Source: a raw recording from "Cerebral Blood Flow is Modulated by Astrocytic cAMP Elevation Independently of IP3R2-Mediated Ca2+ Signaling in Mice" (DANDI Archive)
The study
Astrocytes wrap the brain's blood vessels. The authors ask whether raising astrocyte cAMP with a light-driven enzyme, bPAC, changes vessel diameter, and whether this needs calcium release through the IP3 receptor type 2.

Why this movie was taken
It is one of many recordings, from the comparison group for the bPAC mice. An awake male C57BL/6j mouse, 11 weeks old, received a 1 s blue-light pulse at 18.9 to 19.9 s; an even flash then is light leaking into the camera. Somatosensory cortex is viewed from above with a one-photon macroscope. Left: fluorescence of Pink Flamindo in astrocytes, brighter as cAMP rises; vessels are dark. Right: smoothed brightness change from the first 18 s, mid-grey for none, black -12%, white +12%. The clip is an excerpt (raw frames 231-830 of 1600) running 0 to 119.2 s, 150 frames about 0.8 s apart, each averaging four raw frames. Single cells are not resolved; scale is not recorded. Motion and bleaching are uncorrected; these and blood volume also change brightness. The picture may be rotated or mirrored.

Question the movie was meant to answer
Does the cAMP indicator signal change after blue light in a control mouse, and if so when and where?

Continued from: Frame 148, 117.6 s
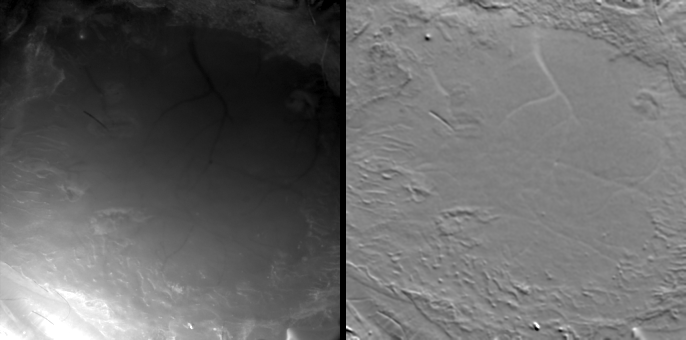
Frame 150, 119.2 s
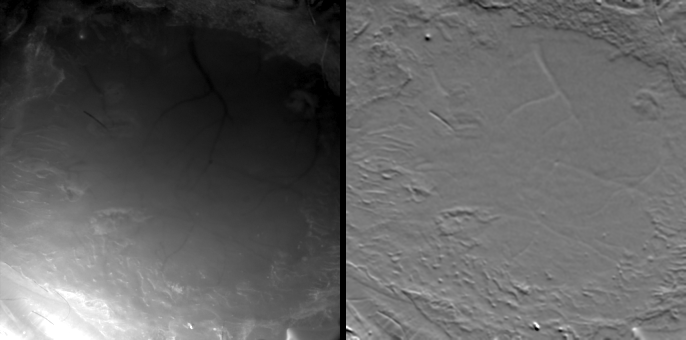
The last episode reverses as the earlier ones did, which answers the question left open at 117.6 s: the astrocytes are left with no raised cAMP signal about 99 s after the blue pulse. Tissue falls by 118.4 s and is about 1.2% below rest again at 119.2 s, a little lower beside the trunk. The excess around the trunk's dim upper end fades early, while the main trunk's shadow is still about 11% weak at 118.4 s and nearly normal only by 119.2 s. That lag fits vessels refilling after a brief loss of blood better than added glow alone. The light lines left on trunk and side branch again accompany unchanged paired edges, pointing to slow displacement.

In this control mouse, then, the only change tied to blue light is the flash during the pulse. The later swings resemble the one before it and probably reflect blood content and movement, over a slow decline of about 1% that may be bleaching. A small or slow cAMP change could still be hidden, and true vessel diameter was not measured here.

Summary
Astrocytes surround cortical vessels, make cAMP with adenylyl cyclases and clear it with phosphodiesterases. Pink Flamindo reports that balance, but haemoglobin and movement also alter the pooled glow. At rest (0-15.2 s) the cortex showed only small, reversible swings, the sharpest at 8.8 s. Around 16-17 s, before blue light, tissue and vessels lightened briefly. During the pulse (19.2 s) central tissue rose about 8%, then fell to about +1% by 20.0 s and to baseline by 20.8 s, as leaked light would.

Similar vessel-weighted lightening returned near 26, 32.8, 50.4, 63-69, 77-78, 97, 101, 107 and 117 s, with central tissue reaching at most about 2% and the trunk about 5% above rest. Each episode reversed within seconds, too fast and too vessel-weighted for cAMP, which in awake mice rises over tens of seconds (PMC6981284). In the larger episodes the trunk's shadow lost about a fifth of its strength and narrowed slightly, where defocus would have broadened it and the small added glow could not have thinned it so far. Falling blood content, starting with tiny jogs of the field, therefore explains the vessels; added light may contribute to the tissue's rise, which was nearly the same absolute amount in dim and bright cortex. Tissue ended about 1.2% below rest, perhaps through bleaching with some blood volume on top. Paired edges grew from a slow, steady drift across the whole clip.

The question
The movie answers this partly. The indicator channel changes with blue light only during the pulse: the 19.2 s rise spans the field, including tissue around the window, and has almost gone by 20.0 s, so leaked light explains it best. From 20.8 to 23.2 s tissue is at or slightly below rest, and no later rise persists through 119.2 s. The 16-17 s transient shows that similar swings occur without blue light.

A large, sustained cAMP rise is therefore not seen in this control mouse. In a bPAC mouse of the same dataset the same pulse left this channel about 14% up once the flash ended, and about 10% up on average from 30 to 50 s, so a response of that kind would have been obvious; three other control recordings with the same pulse, one from this mouse, show none. A small, local or slow rise could still be hidden by blood volume, movement and bleaching.

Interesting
1. The trunk often stays light after tissue has returned towards rest (17.6, 51.2, 79.2 and 98.4 s), and its shadow is still about 7-16% weak when drift is allowed for. Surface vessels might refill later than the capillary bed. Confidence is moderate for the lag, low for the cause. Imaging at a haemoglobin-sensitive wavelength, with vessel diameter, would test it.

2. The episodes recur irregularly, clustered 2-5 s apart near 97-107 s, and are absent from this mouse's recording under ketamine-xylazine. They could follow bouts of movement or arousal. Yet locomotion dilates pial arterioles (PMC7556878), while most dural vessels constrict (PMC4181491), so what kind of vessel the trunk is, and whether pressure or tone empties it, matters. The recurrence is clear, its cause is not. Pupil, whisker and locomotion recordings with a noradrenaline sensor would test this; a cAMP-insensitive indicator would show whether any of the signal is cAMP.

3. Vessel shadows remain at 20.0 s after most of the flash has gone, but nearly vanish by 20.8-21.6 s. Brief, opsin-independent dilation (PMC5290324) is possible, but the trunk's shadow was no wider than at rest and its depth was within resting scatter. Confidence in dilation is low. Faster diameter imaging with blue light blocked from the camera, at several light doses, would decide.

